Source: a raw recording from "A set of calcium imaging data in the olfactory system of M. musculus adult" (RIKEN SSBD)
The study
In vivo two-photon GCaMP imaging at several levels of the adult mouse olfactory system, comparing activity during nasal airflow (natural breathing, artificial sniffing or continuous flow) and during odors at several dilutions.

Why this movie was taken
It is one of many recordings in the collection, not chosen for what it shows. The mouse is living and tracheotomized, with artificial sniffing, one cycle per 0.6 s (inferred). GCaMP3 (brighter when calcium rises) is imaged in mitral/tufted cells of the olfactory bulb, probably dendrites in glomeruli (inferred). Octylamine 1:100 (inferred from the file label) is given for 12 s; onset near 55 s is inferred from sampled trials of the series, not recorded, so the end would be near 67 s. Both panels show the same 362 x 24 µm strip, 0.66 µm per pixel, enlarged 3x. Top: fluorescence in gray, lightly smoothed. Bottom: dF/F against the mean of 48-53 s, 4 µm blur: black no change, red +30%, yellow +80%, white +150% or more, blue -25%, cyan -50%. 289 frames, 0.097 s apart, each the mean of 3 scans, cover 48.0-75.8 s of an 81 s recording. Motion and bleaching are not corrected; detector offset is not subtracted. No outlines of glomeruli or cells are given.

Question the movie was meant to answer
Does fluorescence in this strip change around the odor exposure, and if so where, when and in what direction, and does any change follow the sniff cycle?

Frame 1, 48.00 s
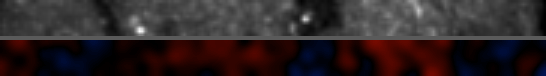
Mitral and tufted cells, the output neurons of the olfactory bulb, each send an apical dendrite into a glomerulus, where axons of olfactory sensory neurons expressing one receptor type excite it. Local interneurons and granule cells inhibit these output cells, so an odor can raise or lower their firing. GCaMP3 reports the calcium that enters during spiking and synaptic drive, but responds over hundreds of milliseconds, so it blurs activity within each 0.6 s sniff. Because the mouse is tracheotomized, a pump draws air through the nose independently of breathing, and airflow alone can drive some sensory neurons. Octylamine will test which dendrites depart from that sniff-driven baseline.

The tissue is now at rest with respect to odor, about 7 s before the inferred onset. Fine-grained labelled neuropil, probably dendritic tufts, is interrupted by two dark gaps that may be vessels or unlabelled borders. The stretch between them is about 120 µm long, plausible for one or two glomeruli. Calcium signal is weakly above the reference mean there and beyond the wider gap, and slightly below it elsewhere. These small departures could be sniff-locked or spontaneous activity, slow drift or noise; one frame cannot separate them.

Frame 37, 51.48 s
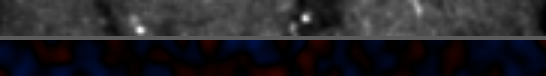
Before any odor is expected, one group of output-cell dendrites is already following the artificial sniffs. In the roughly 70 µm of neuropil just beyond the wider gap, GCaMP3 fluorescence rises and falls once every 0.6 s, with peaks near 48.5, 49.2, 49.7, 50.3 and 50.9 s. The swing is only about 5% either side of its mean, and the largest peak, at 49.7 s, reaches about 12%. This span behaves as one glomerulus, whose mitral and tufted cells share sensory input, so their tufts rise together. Airflow alone probably drives it: in awake mice, airflow evokes responses in the receptor axons of about half of glomeruli (PMC13116878). Slower drift of a few percent rides beneath the rhythm.

The neighbouring stretch at the far end shows no such rhythm, and the stretches before and between the gaps show at most about 1%, so a brightness change or movement shared by the whole strip cannot explain it. The stretch between the gaps, weakly raised at 48.0 s, returns to baseline.

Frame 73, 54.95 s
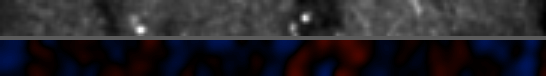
The output-cell dendrites just beyond the wider gap keep following the sniffs, still before any expected odor effect. Their GCaMP3 signal rises in every 0.6 s cycle, near 52.15, 52.7, 53.3, 53.9 and 54.5 s, usually by about 5% above or below the local mean and together across the same roughly 70 µm. Such regular, territory-wide recurrence supports one glomerulus entrained by airflow, probably through airflow-sensitive receptor axons. The small size is expected, because GCaMP3 decays too slowly to follow each burst fully.

The second known rhythm-keeper to consider is the pump itself, which could move tissue, but the bright puncta stay in place and the adjacent far-end stretch does not oscillate, so movement is an unlikely cause. The other dendrites flicker within a few percent of baseline. With odor onset only inferred near 55 s, no odor response is yet evident.

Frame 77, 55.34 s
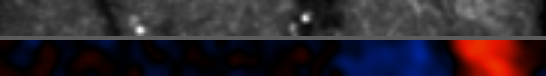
The odor has probably reached the sensory neurons, and the first clear response is abrupt. At the far end of the strip, a roughly 45 µm stretch of neuropil that was near baseline at 55.24 s jumps to about 25-40% above it within one 0.1 s frame. So abrupt a rise across a whole territory fits synchronous receptor-axon drive and mitral/tufted spiking in one glomerulus.

The adjacent 65-70 µm, which was pulsing with the sniffs, is about 5% below reference at 55.24 s and 8% below at 55.34 s. The troughs between its sniff volleys before odor already reached 5-8% below, so this dip is not yet distinguishable from an ordinary trough, and it cannot be said to precede its neighbour's rise. The sharp border between the two stretches supports separate glomeruli.

Dendrites before the wider gap stay near baseline, arguing against a general brightness change.

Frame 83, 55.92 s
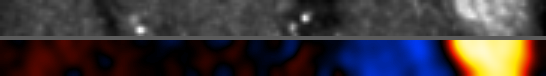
The responding glomerulus fires its first strong odor burst, and its calcium is already falling before a full sniff cycle has passed. GCaMP3 fluorescence in the mitral/tufted tufts climbs from about 25-40% above reference to about 80% in 0.1 s, reaches 150% or more in its core at 55.63-55.72 s (the top of the scale, so the true peak is unknown), then slips to about 105-120% by 55.92 s. Such a rise and early fall suggest a brief volley of receptor input during one inhalation, with spiking then waning; the next sniff should show whether it repeats. The activity fills about 55 µm without spreading, as expected if the tufts are confined to one glomerulus.

The adjacent 70 µm loses its sniff rhythm and falls further. The upswing due near 55.5-55.6 s is reduced to a flicker, and calcium sinks from 8% to about 15% below reference. Its airflow-driven firing has therefore been suppressed, either by inhibition of the output cells or by reduced receptor-axon drive. The tufts between the gaps dip by a few percent and return near baseline, while those before the narrow gap are only faintly raised, too little to call a response.

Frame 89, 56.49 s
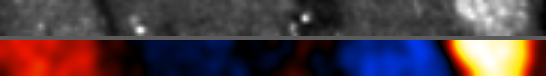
The odor has recruited a second glomerulus, while the first repeats its burst with the next sniff. In the active tufts, calcium climbs again from 56.01 s, reaches the scale's top in the core at 56.11-56.30 s, then slips by 56.40-56.49 s. The two peaks lie about 0.5-0.6 s apart, supporting a fresh volley of receptor input per inhalation. The trough stays near or above 105%, partly because GCaMP3 decays slowly.

The roughly 65 µm of tufts before the narrow gap rises more gradually, to perhaps 10% by 56.30 s, then jumps to about 25-30% at 56.49 s; its faint rise at 55.92 s was probably the start. This jump comes about two sniffs after the first glomerulus's onset, so its receptors may need more accumulated odor, though delayed network excitation or release from inhibition is possible.

The neighbour beyond the wider gap stays about 15-17% low, with its sniff rhythm almost flat. Inhibition could do this, but so could lost sensory drive: in other recordings, suppressed mitral/tufted calcium was nearly always accompanied by reduced glutamate input (PMC8059884). The tufts between the gaps settle only a few percent below reference.

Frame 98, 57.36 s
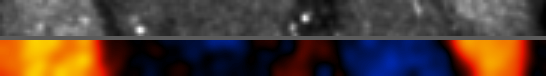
Output activity shifts from the first glomerulus to the second. In the first, the third volley is only a shoulder: calcium in the mitral/tufted tufts stops falling at about 120-125% above reference from 56.49 to 56.88 s, with the core near 135%, instead of climbing back to the earlier peaks. Without new input it should have lost about half of its signal in that time, so a third volley did arrive, about 0.6 s after the second, but it was weaker. Calcium then falls through about 90% at 57.07 s to about 50% at 57.36 s, when a fourth peak would be due. The next volley is therefore weak, late or absent; receptor adaptation, inhibition of receptor-axon release or inhibition of the output cells could explain this.

The second glomerulus climbs in steps: it pauses near 31% from 56.59 to 56.78 s, then reaches about 60% by 57.07 s and holds. Its steps are also about one sniff apart but out of step with the first glomerulus's volleys, suggesting drive at another phase of the cycle and calcium that accumulates between sniffs.

The suppressed neighbour stays about 15% low until 57.27 s, then eases to about 10%. The tufts between the gaps remain near reference.

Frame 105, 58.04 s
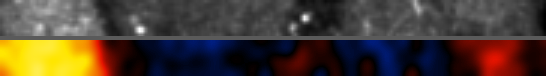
The first glomerulus has nearly stopped firing while odor is presumably still present. GCaMP3 signal in its mitral/tufted tufts falls without a rebound from about 50% above reference to about 17%, highest in the core, over more than a full sniff. The fourth volley is therefore absent or very weak rather than merely late. The fall is smooth, with a time constant near 0.6 s, roughly what calcium and indicator clearance would produce after spiking largely stops. Receptor adaptation or inhibition could end the output.

The second glomerulus rises further, from about 60% to 83%, and its climb carries the sniff rhythm: a peak near 82% at 57.75 s, a dip to 75% at 57.94 s, then another rise. Continued sniff-paced firing there argues against odor delivery having failed, so the shutdown is probably specific to the first glomerulus or its receptors.

The suppressed neighbour is less low, at about 7-11%, and its rhythm reappears faintly, with an upswing near 57.6 s and another beginning at 58.04 s. Suppression is therefore lifting as the adjacent glomerulus quiets, which does not prove that one causes the other. The tufts between the gaps remain a few percent low.

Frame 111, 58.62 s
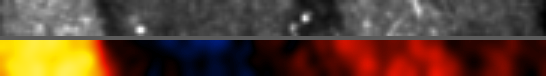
The glomerulus that was held below baseline now escapes suppression and turns active, one sniff at a time. In the roughly 70-75 µm of tufts beyond the wider gap, calcium returns from about 10% low to just above reference at 58.14 s, pauses there until 58.33 s, then rises across the territory to about 20% by 58.62 s. The two upswings come about one sniff apart and continue the faint upswing near 57.6 s, so each probably reflects a volley of sensory input reaching cells whose suppression is fading. The last level already exceeds the largest sniff peak before odor, about 12%, so added drive, from odor or rebound, is more likely than a simple return of the airflow rhythm.

The first glomerulus keeps fading, to roughly 10%, arguing against a shared brightness change and against a revived volley. The second is at 85-95%, with a peak near 58.23 s and a shallow trough near 58.52 s, the sniff ripple that GCaMP3's slow decay would leave on continued firing. Between the gaps, the tufts' core stays slightly low.

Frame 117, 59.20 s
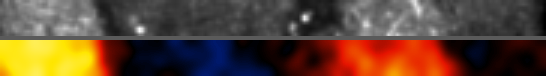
The formerly suppressed glomerulus turns its recovery into sustained output. GCaMP3 signal in its mitral/tufted tufts climbs from about 20% above reference at 58.62 s to 34% at 58.81 s, eases to 28%, then reaches 38% and is still rising at 59.20 s. The peak at 58.81 s comes about one sniff after the previous upswing, so the dip and recovery fit successive volleys. Each cycle leaves calcium higher than the last, as expected if odor drive grows faster than the indicator clears; rebound from suppression could have contributed at the start. Calcium is highest in patches, some along thin processes, perhaps because individual dendrites differ in activity; the broad, persistent rise makes a focus shift a less likely main cause.

The first glomerulus settles near reference, so its output remains off as its neighbour activates. The second holds near 86-95%, with a shallow peak near 58.9 s about a sniff after the one at 58.23 s. The tufts between the gaps briefly reach reference near 59.00 s, then return slightly low, too small a change to interpret.

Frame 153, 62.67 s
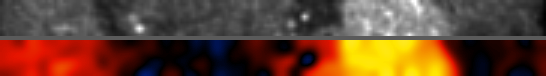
The odor's output now shifts from the second glomerulus to the formerly suppressed one. In the second, GCaMP3 signal in the mitral/tufted tufts declines from about 88% above reference to roughly 60% by 60.36 s and 28% by 62.67 s, with a time constant of 3-4 s. This is several times slower than the first glomerulus's shutdown, so firing probably tapers through receptor adaptation or growing inhibition.

Over the same period the formerly suppressed tufts climb from about 40% to sniff peaks of 85-90% near 62 s, then level off. They climb as a staircase of volleys, about 0.6 s apart, at 59.97, 60.55, 61.22, 61.8 and 62.4 s, each followed by a dip of roughly 10%. Growth over several seconds makes brief rebound less likely and favours delayed odor drive, with release from suppression, acting through the glomerulus's own sniff-locked input. The two levels cross near 60.5-61 s, but the opposite trends do not prove that one glomerulus inhibits the other. They do argue against bleaching or failed odor delivery.

The first glomerulus stays near reference, still silent while odor is presumably present. The tufts between the gaps drift back to a few percent above baseline, with a faint sniff ripple of about 2%.

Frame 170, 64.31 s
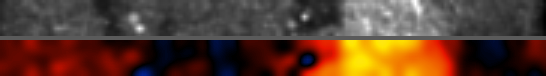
The second glomerulus's output weakens further, and the formerly suppressed one passes its peak while firing with each sniff. In the second, GCaMP3 signal in the mitral/tufted tufts holds near 25-28% above reference until 63.73 s, then drops to about 13-16% by 64.31 s. The remnant shows that some firing may continue. Receptor adaptation or inhibition could cause this decline about 3 s before the inferred odor end.

The formerly suppressed tufts peak at about 90% at 62.96 s, fall to 65% at 63.35 s, and climb back to about 80% near 63.6 s, a full volley in one sniff. Across the interval the level averaged over a sniff declines, from about 80% to the high 60s, falling most on the side facing the first glomerulus. Because the pulses persist as the average falls, the output cells are still being driven by each inhalation, with less drive or less accumulated calcium. The mild decline alongside the second weakens any simple reciprocal inhibition. The first glomerulus and the tufts between the gaps stay near reference, so no general brightness loss explains these declines.

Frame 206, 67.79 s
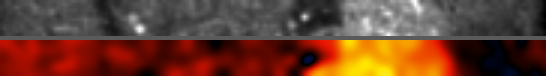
Odor output settles into one glomerulus, and as the odor is probably removed the stretches across the gaps respond. GCaMP3 signal in the formerly suppressed mitral/tufted tufts pulses with every sniff, between about 50% and 70% above reference at first and 40% and 50-60% by 67 s. Its average therefore sinks slowly, from about 60% to below 50%. Repeated volleys, each about 0.6 s apart, show continuing sniff-driven spiking rather than slowly clearing calcium.

The second glomerulus drifts from about 15% to 9%, with a faint sniff ripple. Because this remnant outlasts calcium clearance, weak firing probably continues.

Between the gaps, calcium then rises from about 2% at 67.1 s to 15% at 67.7 s, and the second glomerulus briefly doubles to 20%, while the first stays at reference. The rise starts about 12 s after the first glomerulus switched on, the stated length of the odor, so it is probably a response to odor removal, such as release from inhibition. Three other trials of this strip show the same rise 12.1 to 12.6 s after onset.

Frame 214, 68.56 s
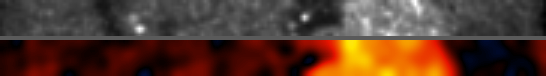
The probable response to odor removal fades within about a second, while the formerly suppressed glomerulus keeps firing with the sniffs. In its mitral/tufted tufts, GCaMP3 signal falls from about 60% above reference at 67.8 s to 42% at 68.08 s and returns to 60% at 68.46 s, one complete sniff volley on top of sustained activity. Fine processes and puncta stay as sharp at the trough as at other times, so focus is an unlikely cause. Lingering odor, prolonged receptor signaling or persistent network excitation could sustain this firing.

The tufts between the gaps hold at about 13-14% until 68.27 s, then ease to about 8%, still above their level before the odor was removed. The second glomerulus falls from its brief peak near 20% to about 7%, so weak firing there is fading after the transient. The first glomerulus stays at or just below reference, so the shared change across the gaps is not a general brightness change.

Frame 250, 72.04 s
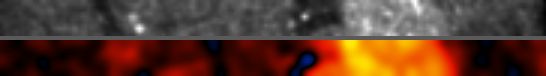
The formerly suppressed glomerulus keeps firing sniff by sniff, with no sign of shutting down, about 5 s after the inferred odor end. GCaMP3 signal in its mitral/tufted tufts swings between about 35-45% and 50-65% above reference once every 0.6 s. The swing of about 10% either side of the mean is twice that before odor. The first glomerulus lost about two-thirds of its calcium in 0.7 s, so slow clearance cannot explain this plateau; each inhalation must be adding new spiking. Octylamine, an amine, may linger in the nasal mucus and keep driving the receptors, or persistent network excitation could amplify the airflow-driven input this glomerulus already had.

The tufts between the gaps stay about 6-11% above reference, higher than before odor removal, with a faint sniff ripple of about 2% that peaks roughly half a cycle away from the active glomerulus. That opposite phase makes stray light from the bright neighbour an unlikely source. The second glomerulus fades from about 6% to 2%, and the first stays within a few percent of reference.

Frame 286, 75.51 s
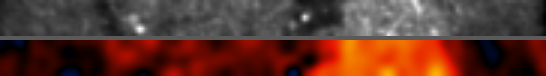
The formerly suppressed glomerulus declines slowly, and its output cells still fire with each sniff about 8 s after the inferred odor end. GCaMP3 signal in its mitral/tufted tufts peaks every 0.6 s, at about 50-59% above reference early and about 48-50% late, and the troughs sink from about 36% to about 28-35%. The level averaged over a sniff falls from about 47% to 40%. The loss is far slower than calcium clearance in the first glomerulus, and the volleys remain full, so drive probably wanes gradually as residual odor or persistent excitation fades.

The tufts between the gaps, already about 8% up, rise broadly to 12-14% from 74.16 s and stay near there, rippling with the sniffs. This second step follows no known stimulus and could be spontaneous activity or relaxed inhibition, though slow drift or a small focus shift could do the same. The second glomerulus only flickers within several percent of reference, and the first remains silent, so neither shows a late response.

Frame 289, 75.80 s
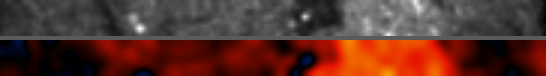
One last sniff volley passes through the formerly suppressed glomerulus, which is still active as the movie ends, almost 9 s after the inferred odor end. GCaMP3 signal in its mitral/tufted tufts rises from 46% above reference at 75.51 s to 52% at 75.61 s, then eases to 41% at 75.80 s, the expected phase of its 0.6 s rhythm rather than a decline. Because its calcium has not returned to baseline, the movie cannot say how long this output lasts or whether lingering odor or persistent excitation sustains it.

The tufts between the gaps stay weakly raised, at about 9-12%, with patches that change from frame to frame, so their late rise persists but its cause remains open. The first and second glomeruli stay within a few percent of reference. The three glomeruli therefore end as they diverged: one fired briefly with the sniffs, one tapered over several seconds, and one went from airflow-driven pulsing through suppression to prolonged sniff-locked firing.

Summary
Receptor-neuron axons excite mitral/tufted dendrites within each glomerulus, while local inhibition can silence them; GCaMP3 reports the resulting calcium slowly. Before odor, the tufts beyond the wider gap already pulsed by about 5% with every 0.6 s sniff, probably driven by airflow. From 55.3 s, three probable glomeruli diverged. The first, at the far end, fired two strong bursts (about 55.7 and 56.2 s, reaching 150% or more in the core) and a weaker third (about 56.8 s), then fell silent by about 59 s. The second, before the narrow gap, stepped up from about 56.5 s, held at 85-95% near 58-59 s and tapered to about 15% by 64.5 s. The third, beside the first, dropped 15-17% and lost its rhythm, recovered by about 58.4 s, reached sniff peaks of 90% near 63 s and still averaged about 40%, pulsing with each sniff, at 75.8 s. The tufts between the gaps barely changed during odor but rose to about 15% near 67.5 s, probably at odor removal, and stayed somewhat raised.

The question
The movie answers most of it. Fluorescence rises fast at the far end (55.34-55.92 s), more slowly before the narrow gap (56.49-58.62 s), falls and then rises for a long time beyond the wider gap, and rises between the gaps about 12 s after onset. Opposite, sharply bordered changes argue against bleaching or motion as the main cause. Sniff-following is clearest in the third glomerulus: about 5% before odor, nearly abolished during suppression, and 9-10% late, with volleys 0.6 s apart until the end. The first glomerulus's bursts and the second's steps follow the same period. No airflow trace is available, so the exact phase is unknown. Three other trials of the same strip reproduce the sequence, but odor identity and timing are inferred and the return to baseline lies beyond the movie.

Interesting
1. The third glomerulus switches from airflow-driven pulsing to suppression and then to prolonged, larger pulsing. The sequence is clear; whether inhibition or loss of sensory input suppresses it is not. Imaging receptor-axon calcium and glutamate release in the same glomerulus, with and without blockers of GABA receptors, would separate these.

2. The first glomerulus stops after three volleys, the last already weaker, while the second still climbs. This could reflect receptor adaptation or inhibition of axon release or output cells. I am confident of the shutdown, not its cause. Blocking GABA-B receptors and varying concentration would help.

3. The third glomerulus's output outlasts the inferred odor end by almost 9 s, still sniff by sniff, while its neighbours between the gaps show a probable response to odor removal. Lingering octylamine or persistent excitation could explain the first, release from inhibition the second. I am fairly confident of both signals, less so of their causes. A photoionization detector would time the odor; stopping nasal airflow after odor end would show whether each inhalation is needed.

